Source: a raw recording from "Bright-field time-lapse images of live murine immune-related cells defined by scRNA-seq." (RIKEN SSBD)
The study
Single live mouse cells were filmed in bright field, then isolated by an automated cell picker and profiled by single-cell RNA sequencing, which gave each cell its type. One set covers three cell lines (T cell, leukemia, hematopoietic progenitor), apparently imaged as a mixture (inferred from the file name); the other covers primary blood mononuclear cells.

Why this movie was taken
It is one of many recordings in a collection pairing each cell's live images with its sequencing-defined type; it was not chosen for any event. This cell was assigned to the T cell line. Greyscale transmitted light, Nikon Ti2-E inverted microscope, 20x objective, one focal plane, no reporter; brightness is optical contrast and depends on focus. There are 30 frames, 1 min apart, 0 to 29 min. The crop is 32 x 32 um (0.32 um per original pixel), enlarged 4x to 0.08 um per pixel, with fixed contrast and no frames dropped or averaged. The crop appears re-centred on the cell in each frame (inferred), so travel across the dish cannot be read. No treatment, stimulus or control is recorded; medium, temperature and substrate are unknown.
Question the movie can be used to ask: do the outline, surface and internal texture of this single cell change over 29 min, and if so how and when?

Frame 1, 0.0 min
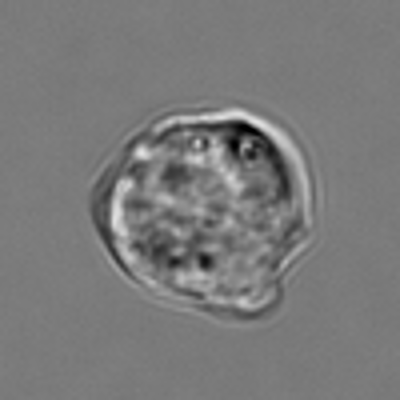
This is a single mouse T-line lymphocyte, about 17 µm across, far larger than a resting blood T cell (typically 6-8 µm) and in keeping with a proliferating, blast-like line. In such cells an actomyosin cortex beneath the plasma membrane sets the shape: myosin tension rounds the cell, while local actin assembly pushes out ruffles and lamellae, and local weakening of the cortex or its membrane attachment lets pressure inflate blebs. A large nucleus usually fills most of the interior, with mitochondria, vesicles and lipid droplets in the remaining cytoplasm. The recording asks whether this surface and interior remodel over half an hour without any recorded stimulus.

At the start the cell is rounded but not at rest. Its margin bulges into a low, smooth flange on one side, and on the opposite side a notch separates a broad convex flank from a small rounded lobe; these are probably protrusions or folds of an active cortex, though one frame cannot tell extension from retraction. The interior is finely mottled with no distinct nuclear border, and a few small refractile bodies near the margin are probably vesicles or lipid droplets. The bounded outline and retained contrast suggest an intact membrane, but do not prove viability.

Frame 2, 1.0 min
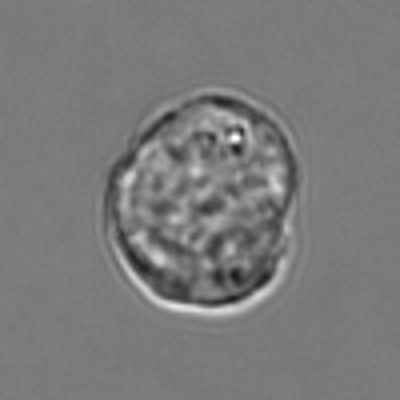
The cell has remodelled its surface within one minute, drawing in most of its protrusions and becoming a smoother oval. The broad flange has shrunk to a narrow rim ending in a shallow step, and the small lobe beside the notch has merged into a continuous curve, leaving only a slight indentation. The opposite end now bulges outward as a smooth dome, so the cell is about 15 by 17.5 µm and has mainly changed shape rather than clearly lost volume.

This speed fits a live actomyosin cortex: myosin probably pulled the protrusions back, while cytoplasm shifted into the dome. In other cells, blebs and ruffles retract over a minute or two. A loosely attached cell could also have rolled, hiding the lobe from profile. The refractile bodies near the dome remain, one now brighter, but that and the altered edge contrast may reflect a change in height or focus, not composition.

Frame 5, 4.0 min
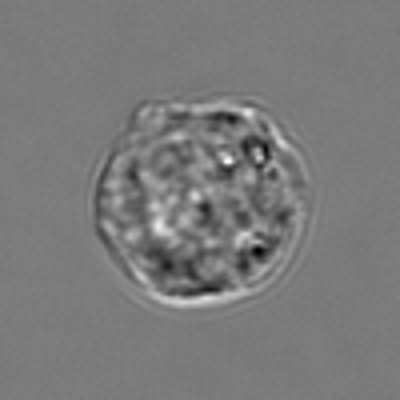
The cell keeps reshaping its surface, and its smoothing by 1 min was only a brief pause. At 2 min it stretched into an oval with a blunt corner beside the refractile bodies; by 3 min it had rounded up, with a small peak and a notched bump on other parts of its margin. Now it is nearly round, about 17 by 16 µm, with a flat-topped, low-contrast shelf on one shoulder and a thin rim along the opposite flank.

Protrusions that form and vanish at changing sites within a minute suggest a cortex whose tension and actin assembly shift from place to place, without a lasting front and rear. The thin shelf could be an actin-driven ruffle or a flattened bleb; without an actin marker I cannot tell.

The cluster of refractile bodies stays in the same sector, which argues against a large in-plane turn, though tilting remains possible. Their switching between bright and dark probably reflects height relative to focus rather than new vesicles.

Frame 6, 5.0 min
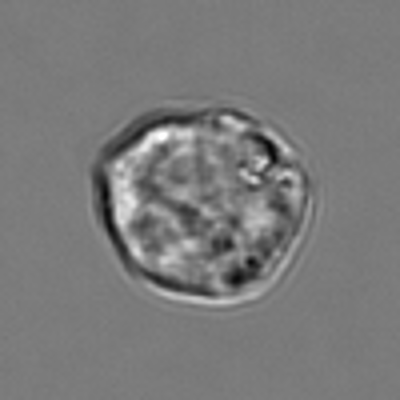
The cell has taken back the thin shelf within a minute, and that shoulder is now a nearly straight edge running to a new blunt corner on the adjoining flank. The body is still about 17 by 15.5 µm, so this again looks like a local change of shape, with no clear loss of volume. A short-lived shelf fits either a ruffle folding back or a bleb being reeled in by a recovering actomyosin cortex. Straight edges meeting at a corner suggest uneven cortical tension, or a membrane fold seen edge-on.

The margin along this side now has a heavy dark edge with a bright band inside. It may have become steeper as the shelf withdrew, but a tilt or focus shift would look similar and could also explain the smoother central texture.

The refractile bodies keep to their sector but sit closer together, beside a dark crescent. They have probably been jostled by cytoplasmic movement or shifted in height; the crescent could be the edge of a vacuole, but one frame cannot establish that.

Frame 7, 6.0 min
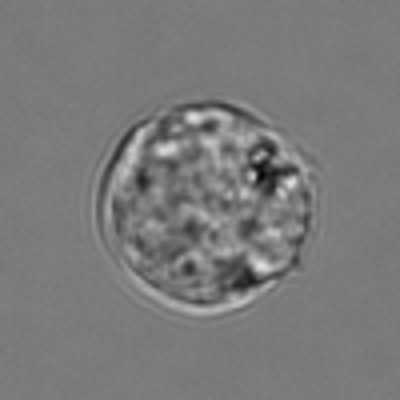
The cell has rounded up again, relaxing the straight edge and blunt corner of 5 min into a smooth arc, while unevenness moves to the flank below the refractile bodies. There the margin is slightly ragged and ends in a small pointed step, beside a short, nearly straight stretch of edge. The body measures about 17 by 17 µm, again with no clear loss of volume. Cortical tension has probably evened out on one side while a small ruffle, fold or retracting bleb deforms the other, in keeping with activity that shifts around the surface without a stable front.

The heavy edge beside the old corner has thinned and the interior looks granular again. Such a quick reversal favours a tilt or height change over reorganised organelles.

The refractile bodies hold their sector, now with dark material between them. The crescent beside them is no longer recognisable, which weakens my suggestion of a vacuole edge; it was more likely a passing optical effect or fold.

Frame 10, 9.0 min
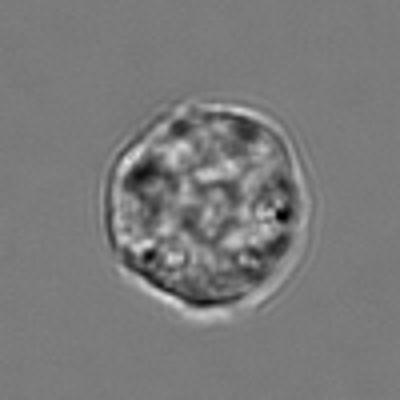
The cell keeps shifting its surface activity while its contents move relative to its outline. At 7 min the flank beside the refractile bodies pushed out a blunt corner; by 8 min it had rounded off, and the lower flanks flattened toward a blunt pole. Now the cell is about 16 by 16.5 µm, with a small notched tip, two nearly straight flanks and a thin rim. Bumps that come and go at different sites still fit local changes in cortical tension or small ruffles, with no stable front.

The refractile bodies no longer hold their sector, as I reported up to 6 min: if they are the same ones, they have moved about a third of a right angle or more along the margin and spread apart. Others now lie near the opposite lower flank, where a small ring was visible at 7 min and a bright body at 8 min. The cell has probably turned and tilted, bringing existing vesicles or droplets into focus, though cytoplasmic flow or organelle transport could contribute. New vesicle formation is not needed to explain them.

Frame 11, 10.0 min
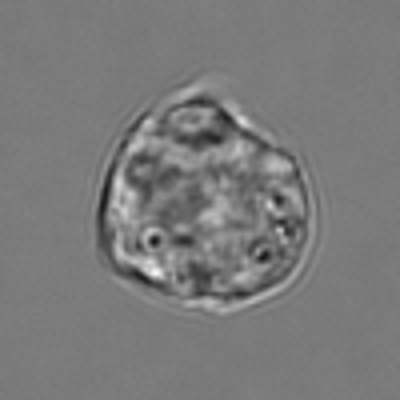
The cell has pushed out a blunt, cone-like bulge at the pole opposite the refractile bodies and drawn in the shoulder beside it, turning a convex arc into a nearly straight, slightly hollow flank. It now measures about 17 by 18 µm, larger in profile than at 9 min, but flattening or tilting could account for that without any volume gain. Local cortical weakening may have let cytoplasm bulge out while tension pulled in the neighbouring flank. A dark band crosses the bulge's base and a faint cap overlies its tip, so a bleb with old cortex beneath it is possible, as is a ruffle or fold seen obliquely.

The refractile bodies stay roughly in the two regions they occupied at 9 min, so this interval gives no sign of another large turn. Several now look like round, dark-centred beads with bright rings, as vesicles or lipid droplets would; with the central texture smoother, a focus or height change is likelier than altered content. The notched tip has also flattened, so surface activity remains dispersed.

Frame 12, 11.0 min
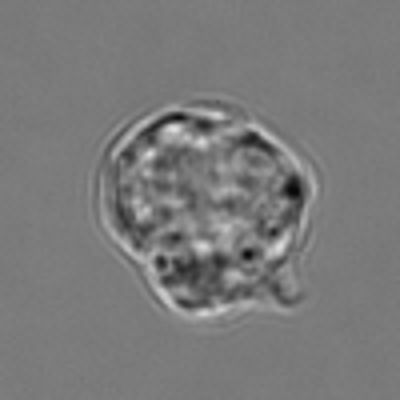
The cell has moved its most prominent protrusion to another part of its surface. It has drawn in the cone-like bulge, leaving a low arc there, and now shows a hooked flap projecting about 3 µm from the flank below the refractile bodies. The flap is pale, with no visible organelles and a dark curved edge. That shape fits an actin-driven ruffle or membrane fold better than a rounded bleb, and 3 µm within a minute is plausible for actin assembly, although tilting could have swung an existing fold into profile. A short uropod-like tail is also possible, but nothing yet shows a lasting polarity.

Beside the flap, an indentation on the opposite lower flank sets off a broad blunt lobe with dark, granular contents, as if the cortex were pulling inward there while cytoplasm filled the lobe. The main body remains about 17 µm across, with no clear volume loss.

Dark-centred beads persist in the lower cytoplasm, slightly displaced. A large dark spot now lies at a margin corner; it may be an organelle moved or refocused, or a fold.

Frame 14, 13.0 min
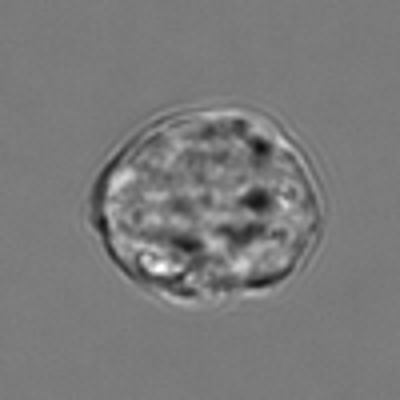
The cell has withdrawn its hooked flap and shown another short-lived protrusion, so the uropod-like tail I considered at 11 min now looks unlikely. By 12 min the flap's flank was a smooth arc and a pale, blunt cone stood about 2 µm out from the lower pole. Now the cone is gone, leaving a flattened, slightly notched edge, and the cell is an oval of about 18 by 15.5 µm. A myosin-tensed cortex probably reeled the cone in while cytoplasm spread sideways, though tilting could fold it out of profile.

The cone is probably new: the flap would have had to swing about half a right angle in a minute, whereas the large dark body by the flank shifted much less, if it is the same one.

That body seems to have moved inward from the margin, favouring an organelle over a surface fold. It and other dark patches now look blurred, while a bright, dark-edged cluster stands out near the lower margin. A tilt or height change would explain this more simply than new vesicles.

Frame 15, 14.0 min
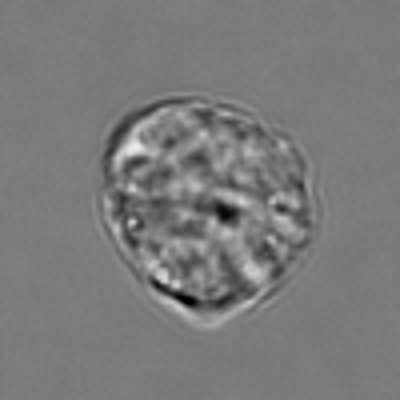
The cell has pushed its lower pole out again, changing from a flattened oval to a teardrop about 17 by 18.5 µm. Two nearly straight flanks meet at a pale cap about 2 µm deep with no visible organelles, beyond a dark arc bounding the granular cytoplasm. The arc may be the old cortex under a fresh bleb, but a tapered tip also fits an actin-rich ruffle or a fold tilted into profile. The pale cone at 12 min was at the same pole, so I should qualify my view that activity is fully dispersed: this region may be a weak or actin-active patch, though turning of the cell leaves that uncertain.

On the opposite shoulder, a small notch now sets off a low lobe, so remodelling is not confined to one pole.

The bright, dark-edged cluster has given way to smaller beads near the margin, and a large dark body lies nearer the centre, probably the same one seen before. With much of the interior now sharper, tilt or refocusing is likelier than vesicle breakup, though cytoplasmic flow may contribute.

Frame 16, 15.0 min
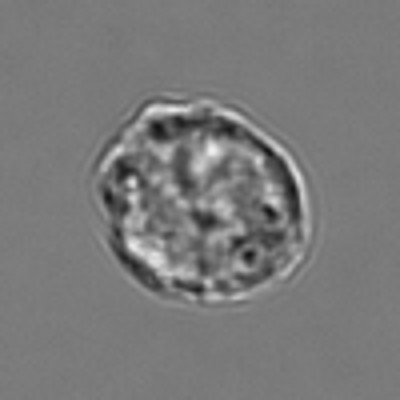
The cell has withdrawn its lower cap within a minute and now deforms mainly on the opposite side. The pointed pole has become a broad, slightly uneven arc, shortening the cell from about 18.5 to 16.5 µm while its width stays near 17 µm. Myosin tension in a rebuilt cortex probably pulled the cap in, though tilting could have folded it out of profile. The far shoulder now carries a pale, flat-topped shelf ending in a corner, with a straight edge down to a second blunt corner. This fits a ruffle or fold, and the notched lobe nearby has smoothed into a thin-rimmed arc. The switch weakens my suggestion of a persistently active lower pole.

A dark body remains near the centre, fainter and slightly displaced, if it is the same one. A dark-centred bead with a clear ring now stands out in the lower cytoplasm, where less distinct granules lay before; an existing vesicle or droplet brought to another height is likelier than a new one.

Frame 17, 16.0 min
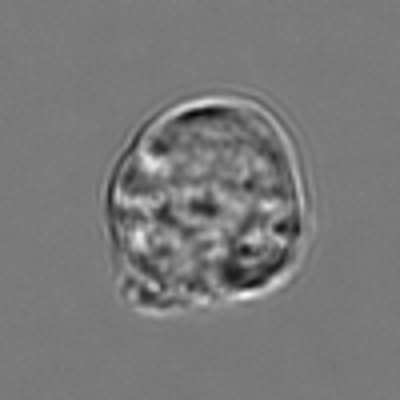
The cell has smoothed its upper shoulder into a broad dome and shifted its surface deformation to the lower flank on the same side. The shelf and blunt corners seen at 15 min are gone, leaving a slight dent. A small ragged lobe, about 6 µm wide, now protrudes beyond a notch and an inner dark arc. Its mottled contents argue against a freshly inflated, organelle-free bleb; a ruffled fold or a lobe of cytoplasm pinched by local cortical contraction is more likely. The cell measures about 16 by 17.5 µm, with no clear volume loss.

The central dark body and two dark beads in the lower cytoplasm persist with only about 1-1.5 µm of displacement, if they are the same ones. That argues against a large turn and favours real remodelling, though a modest tilt could still expose the lobe. The dome is finely mottled, whereas coarser bodies lie mostly below it. It may contain the nucleus, with organelles crowded alongside, but no nuclear border is visible and focus could contribute.

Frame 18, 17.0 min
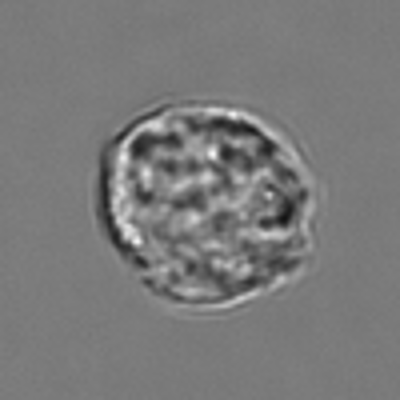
The cell has taken in its ragged lower lobe within a minute, leaving a smooth, slightly flattened arc, and now buckles on the flank across the lower pole from it, where a small notch ends in a pointed step. The upper dome has also lowered, so the cell is about 17 by 16.5 µm, a change of shape without clear volume loss. Cortical tension has probably pulled the lobe back while a small fold or ruffle formed elsewhere, though a tilt could hide one fold and reveal another.

Coarse dark and bright bodies now fill the region that was finely mottled under the dome, which weakens my suggestion that the nucleus lay there in plain view; organelles above or below it may have come into focus. The two dark beads cannot be matched with confidence, and a dark crescent around a bright point now lies beside the new notch. With the opposite edge also darker and broader, a turn or height change probably accompanies the surface remodelling, so this interval supports it less firmly than the last.

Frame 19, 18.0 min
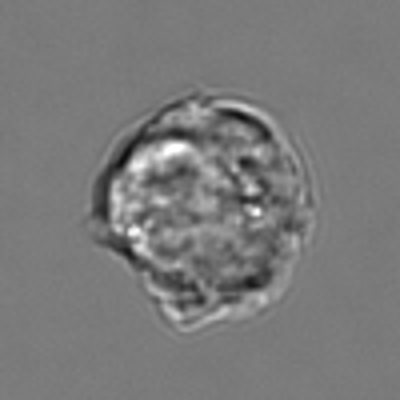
The cell has pushed out thin material at several places on its margin at once, rather than trading one protrusion for another. A pale, pointed flap now stands out from one flank, a low-contrast shelf covers the upper shoulder, and a blunt, folded corner extends the lower pole. The notch of 17 min has given way to a thin, double-edged rim. The cell has lengthened from about 16.5 to 19 µm while staying 17-18 µm wide, and its profile has grown by only about 5%. Ruffles or folds at the two poles are enough to explain that, so swelling is not required. Angular, creased edges favour actin-driven ruffles over rounded blebs.

Dark and bright arcs set off a rounded inner mass from these margins. It may be the thicker cell body, perhaps containing the nucleus, but no nuclear envelope can be identified. The dark crescent is gone and a bright, dark-edged cluster lies farther inward, possibly the same organelles. With coarse bodies elsewhere replaced by smoother texture, a tilt or focus shift probably exaggerates the change, though it would not easily account for protrusions on several sides.

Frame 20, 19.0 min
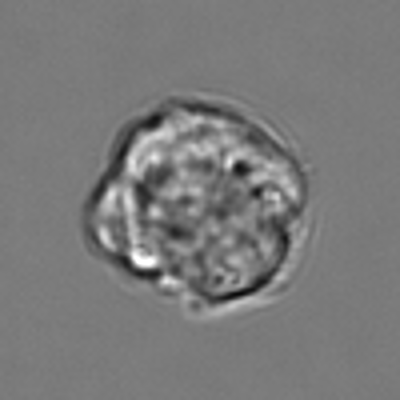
The cell has drawn in its widespread thin margins and gathered one flank into a broad lobe. The profile shrinks from about 18 by 19 to 18 by 17.5 µm as the folded lower corner withdraws, which fits ruffles retracting rather than loss of volume. Where the pale pointed flap stood, a rounded lobe about 3.5 µm deep now meets the body along a bright, nearly straight line. It may be a thickened, folded-back ruffle or a bleb filling with cytoplasm; the line could be a membrane crease or the old cortex.

Granular cytoplasm now reaches the upper shoulder, and the dark arc bounding the inner mass at 18 min is gone. That mass was therefore more likely outlined by a passing fold or height difference than by the nucleus. A steep inner edge with a pale rim now curves around the opposite lower flank, ending in a notch.

Two dark bodies in the upper cytoplasm, if the same ones, have moved only about half a micrometre, which argues against a large turn. The brighter cluster beside the new lobe may be refocused organelles or light bent by the fold.

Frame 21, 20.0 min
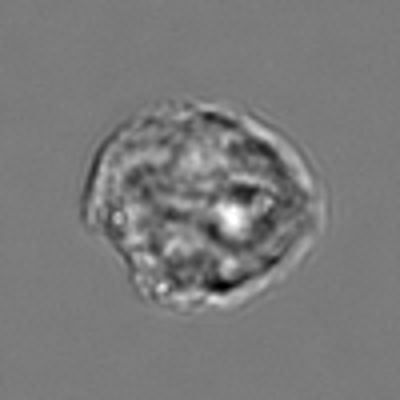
The cell has unfolded the lobe it gathered by 19 min and spread sideways, widening from about 18 to 19 µm including its thin rim while shortening to about 16.5 µm, so swelling is not required. The bright crease is gone and that flank is now a shallow arc ending in a step, which favours a membrane fold over the old cortex beneath a bleb. Below the step, a slightly hollow edge leads to a low lobe containing small beads. On the opposite flank, the notch has filled out into a blunt, thin-rimmed corner, probably a ruffle or local spreading under uneven cortical tension.

A bright patch about 3 µm across, edged by dark crescents, now lies inside that corner, where granular cytoplasm was before. It could be a fluid-filled vacuole, such as a macropinosome closed from a ruffle, but a surface bulge or fold focusing light would look similar; its persistence would help decide. The neighbouring dark body and bright cluster, if the same, moved only about 1 µm, though texture changes elsewhere suggest some tilt or refocusing.

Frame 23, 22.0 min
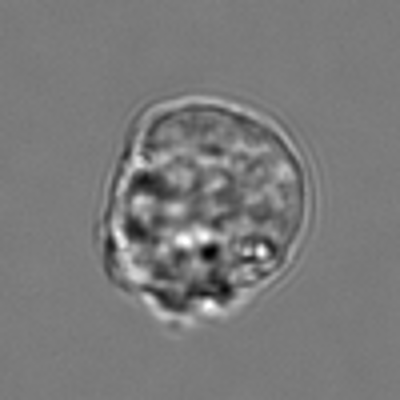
The cell has gathered its surface irregularities toward the lower pole and one flank, while the rest of its margin has become a smooth dome. By 21 min the thin-rimmed corner had rounded off and the opposite flank had bulged into a blunt cone above a notch. Now the cone has flattened into a nearly straight, double-edged flank, and a ragged tip extends the lower pole. The cell narrowed from about 19 to 16.5 µm and lengthened to about 18.5 µm, so redistribution under uneven cortical tension needs no volume change.

The bright patch disappeared within a minute, weakening my macropinosome suggestion; a transient fold or bulge focusing light is likelier. Between 21 and 22 min the paired bright beads, if the same, moved nearly 2 µm toward the lower pole, and a dark body near the cell centre, if the same, moved nearly 3 µm the same way. A simple in-plane rotation would move the centre least, so tilting or cytoplasmic flow toward the extending pole probably contributed. Coarse organelles now crowd below the finely mottled dome. A nucleus may occupy it, but its border remains unseen.

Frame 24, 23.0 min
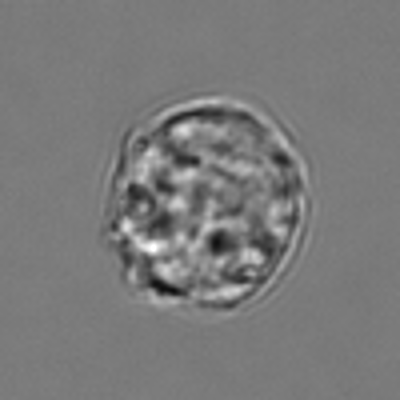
The cell has drawn in the ragged extension at its lower pole, leaving a smooth arc along most of that end. It shortens from about 18.5 to 17 µm while its width stays near 16.5 µm. Myosin tension probably pulled the tip back, though tilting could have folded it out of profile, so the smaller outline need not mean lost volume. Irregularity now gathers on the adjoining lower flank, where the nearly straight edge has broken into small bumps beside a dark slit, probably a membrane fold or the base of a collapsing ruffle. A shallow step also marks the upper shoulder.

The central dark body, if the same, has moved only about 1 µm, which argues against a large in-plane turn. The paired bright beads have given way to a pale, blurred patch in the same area, so refocusing is likelier than vesicle loss. Coarse dark and bright bodies now lie within the formerly fine-textured dome, which again weakens my suggestion that it marked the nucleus.

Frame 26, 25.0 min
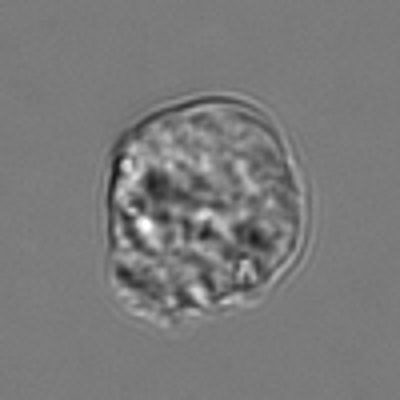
The cell has turned its lower pole back into its most active margin, while its upper surface stays smooth. At 24 min the bumps on the lower flank had rounded off and a blunt, creased cone stood out from the pole. That cone has now given way to a broader, ragged lobe shifted toward one flank, with a slightly hollow edge beside it. The cell has lengthened from about 17 to 18.5 µm at a width of about 16 µm. The creased, uneven edge fits ruffling or folding better than a smooth bleb, though tilting could add to it. Because irregularities keep returning here from 22 min, my doubts at 15 min about a recurrently active pole now look too strong, although no stable front is evident.

A refractile cluster near the opposite lower flank, if the same, stayed within about 1 µm throughout, which argues against a large in-plane turn. The dome is finely mottled again above coarser organelles; a nucleus there is possible again, but focus shifts could also produce this alternation.

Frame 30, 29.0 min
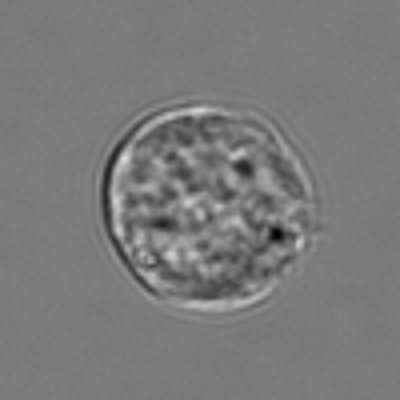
The cell ends the recording by throwing out its most bleb-like protrusion and then rounding up. At 26 min a smooth lobe about 6 µm wide and 3 µm deep stood out from the flank that had been nearly straight, while the lower pole stayed ragged. By 27 min both had been largely taken in, probably as pressure bulged a weakened patch of cortex and actomyosin tension then recovered, though a thick fold tilted into profile could look similar. The last two minutes brought smaller changes: a step and blunt corner at 28 min gave way to a nearly round cell of about 17 by 16.5 µm, with one small irregular patch on the flank.

A compact dark body near that patch, if the same, persists from 27 min but shifts about 2 µm per minute, suggesting a dense vesicle or droplet carried by cytoplasmic movement or turning. Over 29 min the outline repeatedly remodels and recovers, without a lasting front, division or clear collapse; interior changes remain confounded by focus.

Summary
This T-line lymphocyte probably sets its shape through an actomyosin cortex: myosin tension rounds the body, actin assembly pushes out ruffles, and locally weakened cortex may bulge into blebs. The cell started with a flange and a notched lobe (0 min) and smoothed them within a minute. It then made and withdrew short-lived shelves, corners and flaps, including a cone at 10 min, a hooked flap at 11 min and a pole cap at 14 min. At 18 min thin margins stood out at several places at once; by 19 min they had largely retracted and one flank had gathered into a folded lobe. The lower pole was often active from 22 to 26 min, a bleb-like lobe appeared at 26 min, and the cell was nearly round at 29 min. The main body stayed about 15.5-19 µm across and its profile area varied by only about 3% (standard deviation) with no clear trend, so redistribution of cytoplasm explains most changes without volume loss. The cell showed no division, clear collapse or lasting front. The mechanism is inferred, since neither actin nor myosin was labelled.

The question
The movie answers this partly. It shows clearly that the outline and surface change, repeatedly and reversibly, often between consecutive frames: compare the notched cell at 0 min, the compact one at 9 min, the cornered shelf at 15 min, the folded lobe at 19 min and the nearly round cell at 29 min. The changes form no steady trend. The pattern of bulges is almost uncorrelated from one minute to the next (about 0.05), whereas in a polarised cell of the same T line it stays alike (about 0.8). This cell therefore keeps no stable front and rear, and most of its protrusions last less than about a minute or turn out of view. In other cells bleb retraction takes 1-2 min (PMC4632591), so such turnover is plausible. Tilting or rolling may contribute, but would not easily explain protrusions on several sides at 18 min, or changes while internal bodies hold their place (15-16 and 22-23 min). Internal texture also changes: over most minutes it matches no better than between distant frames, and no in-plane rotation restores the match. With one focal plane, I cannot separate organelle movement from tilt or refocusing, and bodies followed between frames are only probably the same. One-minute sampling also misses how protrusions start and how fast they grow.

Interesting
1. The lower pole and its flanks protruded repeatedly (11, 12, 14, 16, 18 and 22-26 min). From 11 min the farthest bulge lay on the lower half in about 14-18 of 19 frames, depending on where the edge is drawn, with no clear bias before. This could mark a weak cortical patch or an incipient polarity. My confidence is low to moderate, because other regions were active, the cell may turn, and another rounded T-line cell leaned the same way, so uneven illumination may contribute. Faster 3D imaging of labelled F-actin, myosin and membrane, with a fixed intracellular landmark, could test it.

2. The cell seems to make two kinds of protrusion: creased, angular margins (18 min) and a smooth lobe (26 min). It may alternate between actin-driven ruffling and pressure-driven blebbing. In primary T cells, partial loss of Arp3 disrupts lamellipodia and favours blebs (PMC7028084), so one cell type can make either. My confidence is moderate for the shapes and low for the mechanisms. Imaging whether actin arrives before or after the membrane moves, with Arp2/3 or myosin inhibition, would separate them.

3. Dark-centred beads and dense bodies appear at several times (10, 15 and 29 min). They could be lipid droplets, lysosomes or other vesicles. I am confident that such structures are present, but not of their identity or continuity between frames. Lipid-droplet and lysosome dyes with fast z-stacks would identify and track them.

